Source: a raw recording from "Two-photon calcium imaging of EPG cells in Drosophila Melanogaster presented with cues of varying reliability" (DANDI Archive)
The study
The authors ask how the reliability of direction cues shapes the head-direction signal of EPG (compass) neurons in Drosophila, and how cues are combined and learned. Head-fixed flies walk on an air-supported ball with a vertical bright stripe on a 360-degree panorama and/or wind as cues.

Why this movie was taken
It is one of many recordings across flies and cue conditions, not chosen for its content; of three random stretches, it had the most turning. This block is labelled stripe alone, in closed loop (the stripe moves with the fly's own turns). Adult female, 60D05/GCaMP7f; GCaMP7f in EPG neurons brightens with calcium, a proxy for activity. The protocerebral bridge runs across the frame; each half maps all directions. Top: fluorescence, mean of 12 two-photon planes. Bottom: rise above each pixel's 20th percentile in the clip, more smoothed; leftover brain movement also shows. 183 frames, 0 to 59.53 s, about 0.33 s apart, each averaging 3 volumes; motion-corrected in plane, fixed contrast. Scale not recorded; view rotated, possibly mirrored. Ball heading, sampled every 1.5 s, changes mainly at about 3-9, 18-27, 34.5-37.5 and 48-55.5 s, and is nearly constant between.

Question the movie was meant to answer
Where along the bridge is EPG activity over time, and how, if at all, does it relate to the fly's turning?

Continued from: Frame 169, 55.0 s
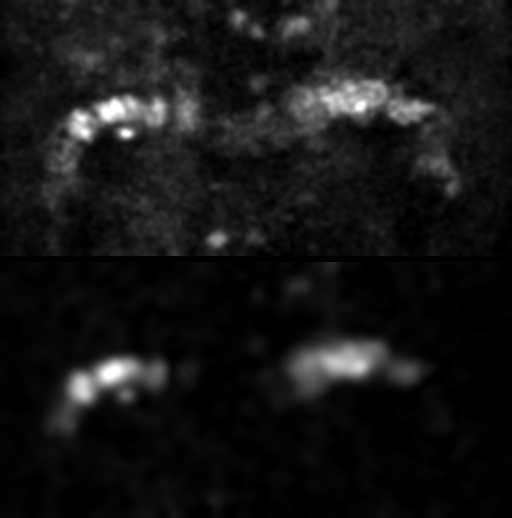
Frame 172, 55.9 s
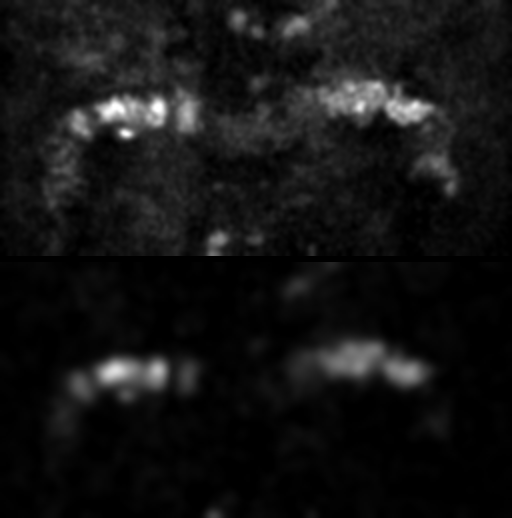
The EPG bump keeps sliding back against its original direction, smoothly and in both halves, undoing most of its last advance while the fly hardly turns. In one half the glomerulus that led at 53.0 s dims steadily. The medial member of the old pair brightens and nearly matches the pair's lateral member, still the peak, by 55.9 s. The off-midline glomerulus, silent through the advance, begins to rise weakly from 55.6 s. In the opposite half the medial edge fades while the bend glomerulus strengthens until it rivals that half's peak.

Recruitment ahead and loss behind, matched across the bridge, mean one bump is really moving. The recorded heading does not supply the push: it rises by 13 degrees between 54.0 and 55.5 s and then stays at 245, whereas the bump falls back by about 75 degrees from 54.0 to 55.9 s. Calcium lag could smear this but not reverse its sign. A correction by recurrent circuitry or visual input is therefore more likely than rotation signals, and the offset between bump and heading changes here.

The peak glomeruli dim slightly, so activity is being redistributed rather than boosted; falling movement-related drive as the turn ends is a possible reason.

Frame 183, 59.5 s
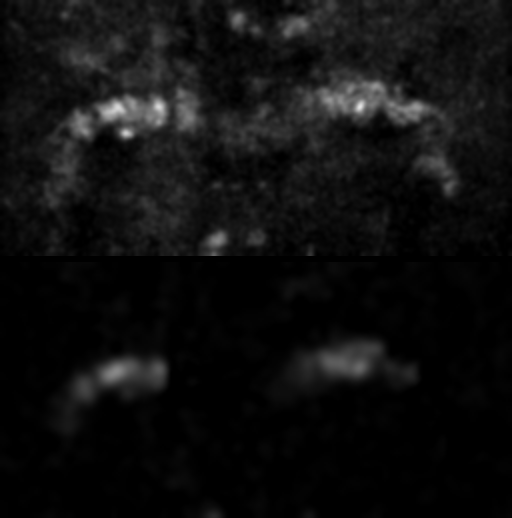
The EPG bump stops sliding back, loses amplitude while heading is constant, and gives up part of its last swing. In one half the off-midline glomerulus fades first, reaching baseline by 57.6 s. The bright pair dims together until its two members are about equal, then the lateral one leads clearly by 59.5 s. In the opposite half the bend glomerulus falls from rivalling the peak to weak activity, while the peak dims less and faint calcium persists on its midline side. Both copies therefore lose mainly their seam-side flank, a matched shift of roughly half a glomerulus in the original direction, although slow calcium decay after the reversal probably contributes.

This is another still period in which direction broadly outlasts activity. Recurrent excitation and the steady stripe probably hold the position as movement-related drive falls.

Across the movie, the bump moves with the sign of the turn in 11 of 12 sampled turns larger than 15 degrees, so the expected directional match holds. It is loose, though: the shift averages about a third of the turn, one turn of nearly 300 degrees moved the bump back by only about one glomerulus, and some shifts come with no turning.

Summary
EPG neurons hold the fly's direction as one activity bump on a ring, copied into each half of the protocerebral bridge with a small fixed offset [PMC9477501]. Recurrent excitation and broad inhibition probably hold it in place, while rotation signals and stripe motion probably move it.

The movie shows paired bumps that shift together. Activity begins near the seam, where the two ends of a half represent neighbouring directions (0 s). It moves away and back between 2 and 9 s, then stays near the off-midline glomerulus while fading and recovering (9-19 s). It swings to the seam at 20 s, waits there while the fly pauses, and leaves again by 24-27 s. After fading, it surges at 34.7-35.7 s, slips back, and advances by 37.6 s. It then dims until about 48 s, surges at 49 s, slips back slightly, and steps to its farthest position by 53-54 s. It slides back by 55.9 s and weakens near that place until 59.5 s. The bump never completes a full circuit of the ring.

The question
The movie answers this largely. Where activity lies is clear: the outer end of one half and the innermost glomeruli of the other at 0 s; the off-midline glomerulus and opposite outer arm at 19.0 s; and, by 49.4 s, glomeruli further lateral in one half and nearer the midline in the other.

Large shifts mostly fall in turns, and their direction usually matches: negative turns take the bump toward the starting seam (4.5-6, 19.5-21, 49.5-51 s) and positive turns take it away (7.5-9, 22.5-27, 36-37.5, 48-49.5, 51-54 s). Of 12 sampled turns above 15 degrees, 11 agree in sign, and all 12 do if the bump is read 0.3 s later. The gain is low: the bump moves about a third as far as the fly turns, against about 0.9 in the same fly with stripe and wind, read the same way. The clearest failures are a turn of nearly 300 degrees at 3-6 s that moves the bump back by only about one glomerulus, and a 75 degree slide back at 54-56 s without a turn back. Stripe drive cannot be separated from self-motion.

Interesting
1. Bump amplitude changes separately from position: summed activity is about 1.7 times higher during turns, and it fades over seconds when heading is constant. Yet recovery can begin before any recorded turn (from 16.7 s, and at 34.7-35.7 s with only 5 degrees of turning). Elsewhere amplitude follows rotational speed, partly through dopamine neurons [PMC9729112]; forward walking or arousal could add to this. I am fairly sure of the pattern, not the cause. Test by aligning amplitude to forward and rotational speed, including straight walking.

2. The bump is poorly anchored to the ball heading. Heading is near 0 both at 0-3 s and at 38-48 s, but the bump sits two to three glomeruli further along the second time. It also slips by about half a glomerulus toward the seam while weak and still (30-34 s). Under-integrated turns or a weak learned hold by the stripe could both do this. Confidence is moderate for the mismatch, low for the cause. Test with finer ball and stripe data, and by jumping the stripe.

3. Seam-tuned glomeruli in both halves rise faintly beside a strong main bump twice, at 37.6-38.9 s and 50.7-51.7 s. This may be a brief competing bump that escapes inhibition. Both times heading is within about 25 degrees of its starting value, when the bump was at the seam, so the stripe may be exciting its earlier match. Confidence is low, from two short episodes. Test by seeking recurrences at that heading, by imaging the ellipsoid body, and by weakening inhibition.

